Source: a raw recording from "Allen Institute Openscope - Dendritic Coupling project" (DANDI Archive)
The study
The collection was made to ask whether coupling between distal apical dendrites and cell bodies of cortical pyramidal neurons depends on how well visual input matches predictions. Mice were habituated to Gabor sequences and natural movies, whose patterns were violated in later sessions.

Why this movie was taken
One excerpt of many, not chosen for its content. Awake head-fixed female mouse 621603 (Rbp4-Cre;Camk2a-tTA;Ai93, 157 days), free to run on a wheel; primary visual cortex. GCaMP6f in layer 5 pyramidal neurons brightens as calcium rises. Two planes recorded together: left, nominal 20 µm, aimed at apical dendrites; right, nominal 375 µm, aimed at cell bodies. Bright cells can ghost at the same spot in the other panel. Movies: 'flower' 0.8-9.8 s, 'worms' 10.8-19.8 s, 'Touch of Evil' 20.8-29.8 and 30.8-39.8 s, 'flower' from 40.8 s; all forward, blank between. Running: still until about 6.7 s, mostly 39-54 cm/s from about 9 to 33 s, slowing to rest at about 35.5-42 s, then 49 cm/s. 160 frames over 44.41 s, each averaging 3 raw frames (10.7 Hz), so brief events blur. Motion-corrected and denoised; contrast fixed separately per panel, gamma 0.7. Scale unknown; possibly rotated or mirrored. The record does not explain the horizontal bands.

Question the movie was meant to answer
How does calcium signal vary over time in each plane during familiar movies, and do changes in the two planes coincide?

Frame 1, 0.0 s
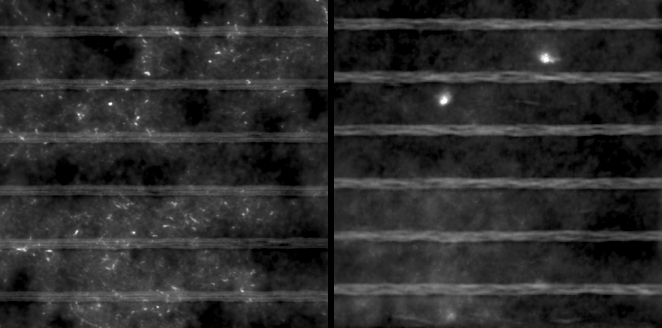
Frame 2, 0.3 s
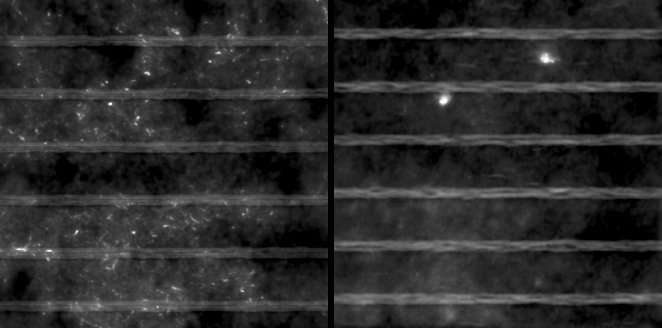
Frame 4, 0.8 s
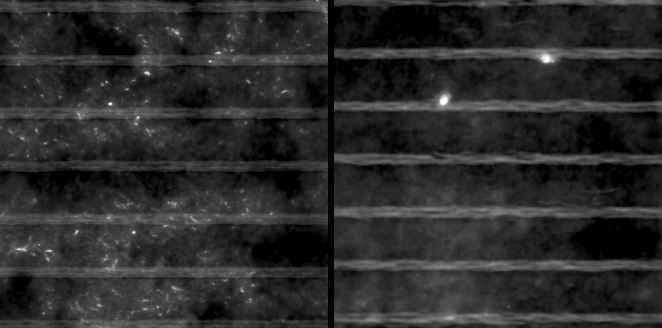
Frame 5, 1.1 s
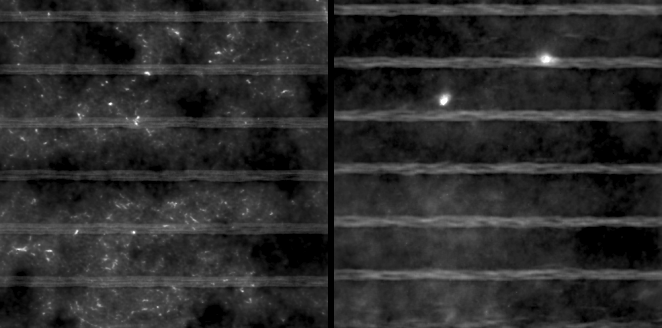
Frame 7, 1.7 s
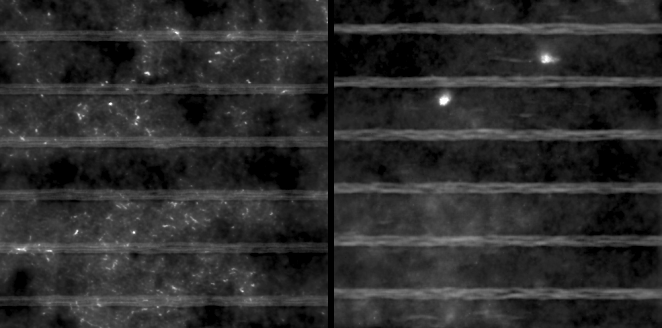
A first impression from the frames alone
Tuft flashes appear almost only during running, while somata also fire at rest. The tuft segments hold a nearly static pattern in both rest periods (0-6.7 s and about 35.5-42 s). Their conspicuous flares fall between about 8.1 and 34.1 s and after running resumes. In the deep plane one soma starts rising at rest near 5-6 s, and others fire at rest at 37-38 s and 38.5-38.8 s with no tuft counterpart. One reading is that locomotion or arousal favours tuft calcium entry or soma-to-tuft propagation, while somatic firing remains possible without it. This would be a state-dependent difference directly relevant to the coupling question. The tuft is also quiet for stretches of running, so running may permit tuft activity without being sufficient. Sampling of different cells in the two planes is a strong alternative.

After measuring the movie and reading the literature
Dendrite flashes cluster in running, but need none
In this 44-second clip 85 of 86 dendrite spots near the brain surface had their brightest moment outside the two rest periods, while at least two deep cell bodies also fired at rest, but the same mouse on another day showed many dendrite flashes while standing still, and whether running changes the link between a cell body and its own dendrite could not be tested.

The tests this claim most needs could not be run: no cell body here can be followed to its own tuft, there is no pupil record, and the clip holds two rest bouts. What follows concerns two imaged planes, not coupling within cells.

The tuft flashes are real and strongly biased to running. Of 86 flashing tuft spots, 85 peak outside rest. Large onsets number 98 in 24 s of running and three in 13 s of rest. Tuft registration and focus look unchanged, and loosely matched film segments show the same bias.

Cell bodies are biased too, 10 of 12 peaking outside rest, but at least two fire clearly at rest, near 35.5-38.8 s and 38.8 s. The early 'rest' rise begins near 6 s and peaks as running starts.

Do the planes differ? In this clip, probably. Tuft activity at rest falls to about 6% of its non-rest level and cell-body activity to about 45%, a gap as large in only 1 or 2 of 160 time shifts. Most of it comes from the second rest, and the idea was formed on this same clip. Treating co-active segments as one cell weakens it (p 0.09-0.30; 0.043-0.28 without bleed-through). In a second mouse the direction repeats, but 10-32 of 135 shifts match it and one surge supplies much of it.

A gap between planes is not a change in coupling. The cell body firing at rest has no tuft partner during running either, so its tuft may be out of view. Counting tuft onsets near somatic events by state gave nothing usable, with four events at rest.

Running is not required. The same mouse three days later never runs, yet shows 423 large tuft flashes in 44.7 s, over 172 spots, plainly visible as bright branches. Depth and stimulus differ, so rates should not be compared. That activity dies away without any running change, which shows that slow epochs alone can produce quiet stretches and that a 44 s excerpt can mislead.

The nearest paper, on traced layer 5 cells in awake mouse V1, reports that running raises tuft signals, that about 40% of somatic events never reach the tuft, and that running does not alter coupling. A tuft that registers only strong events would look more all-or-none than the cell bodies without any coupling change; that is inference, not tested here. No paper of this dataset was found. Traced pairs over many stops, with pupil and a calcium-independent focus reference, would decide.

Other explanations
1. State-dependent soma-to-tuft propagation or tuft calcium entry (first reader), about 0.15. For: between-plane difference, 1-2 of 160 shifts. Against: no matched soma-tuft pair; not secure in the second animal, 10-32 of 135 shifts; still mouse with 9.5 tuft events/s, so running is not required; published null for locomotion on coupling.
2. Coincidence of slow population epochs with only two rest bouts, about 0.2. For: tuft onsets pause 1.7-2.2 s within running; in the still movie tuft activity falls from 309 to 10 active pixels without any change in running. Against: lowest of 160 shifts, but shifts of one smooth 44 s trace are not independent and the idea came from this clip.
3. Film content, about 0.05. Against: loosely matched segments 7 vs 1 and 7 vs 0. Order and familiarity not controlled.
4. Axial motion, about 0.03. Against: tuft shift at most 0.1 px, correlation 0.737 vs 0.739, flashes confined to branches. No calcium-independent channel; the deep plane shifts up to 1 px.
5. Projection, averaging, display, about 0.02. Nothing is projected in depth. Averaging 3 raw frames dims brief events equally in both states, but could hide small rest events. Clipping caps large events. Bands are masked; bleed-through is excluded.
Excerpting matters most: 44 s of a long session yields two rest bouts, so the strict 'almost only' could be an excerpt effect (rival 2).

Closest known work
Nearest: PMC6974354 (opened in passages), Francioni, Padamsey and Rochefort 2019. Same: awake mouse V1, layer 5, tuft and soma calcium, rest versus running. It reports that locomotion raises mean tuft signal (Figure 1H caption, p=0.003), that about 40% of somatic events attenuate before the distal tuft, that only 1.4% of tuft events lack a somatic event, and that neither locomotion nor transitions change compartment-specific events (Figure 5 and its supplement, by caption). It cites Beaulieu-Laroche et al. 2019 as also finding no effect on coupling (not opened). Differs: sparse labelling, traced cells, gratings or darkness, against dense labelling, natural movies, untraced cells here. Left as new: only that in one clip the tuft plane drops more than the deep plane at rest, mostly in one 6.5 s bout.
PMC10860604 (opened in passages) and PMC10192216 (opened in passages): related L5 dendrite and soma data; passages seen show no rest/run comparison of planes.
PMC13537764 (abstract opening only): tuft versus soma encoding in frontal cortex.
PMC8967903 (abstract only): says earlier work found running speed positively correlated with V1 activity; not about dendrites.

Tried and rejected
A noise-scaled detector was useless in the denoised clip, passing thousands of trivial events; replaced by raw-unit thresholds. A first version of this report said the planes do not differ, from grouped event counts alone (p 0.09-0.30); direct shift tests of the difference went against that (1-2 of 160), so that statement is withdrawn and its probability lowered. Tuft partners for 8 somata: only E marginally passed, on one event. Event-by-event coupling by state: uninformative, four rest events. rec_15983678 as a still control: no resolvable dendrites. In undenoised rec_15984254 low thresholds count noise, so higher ones are used. Mean brightness was not used, as it drifts and is nearly shared by the two panels.

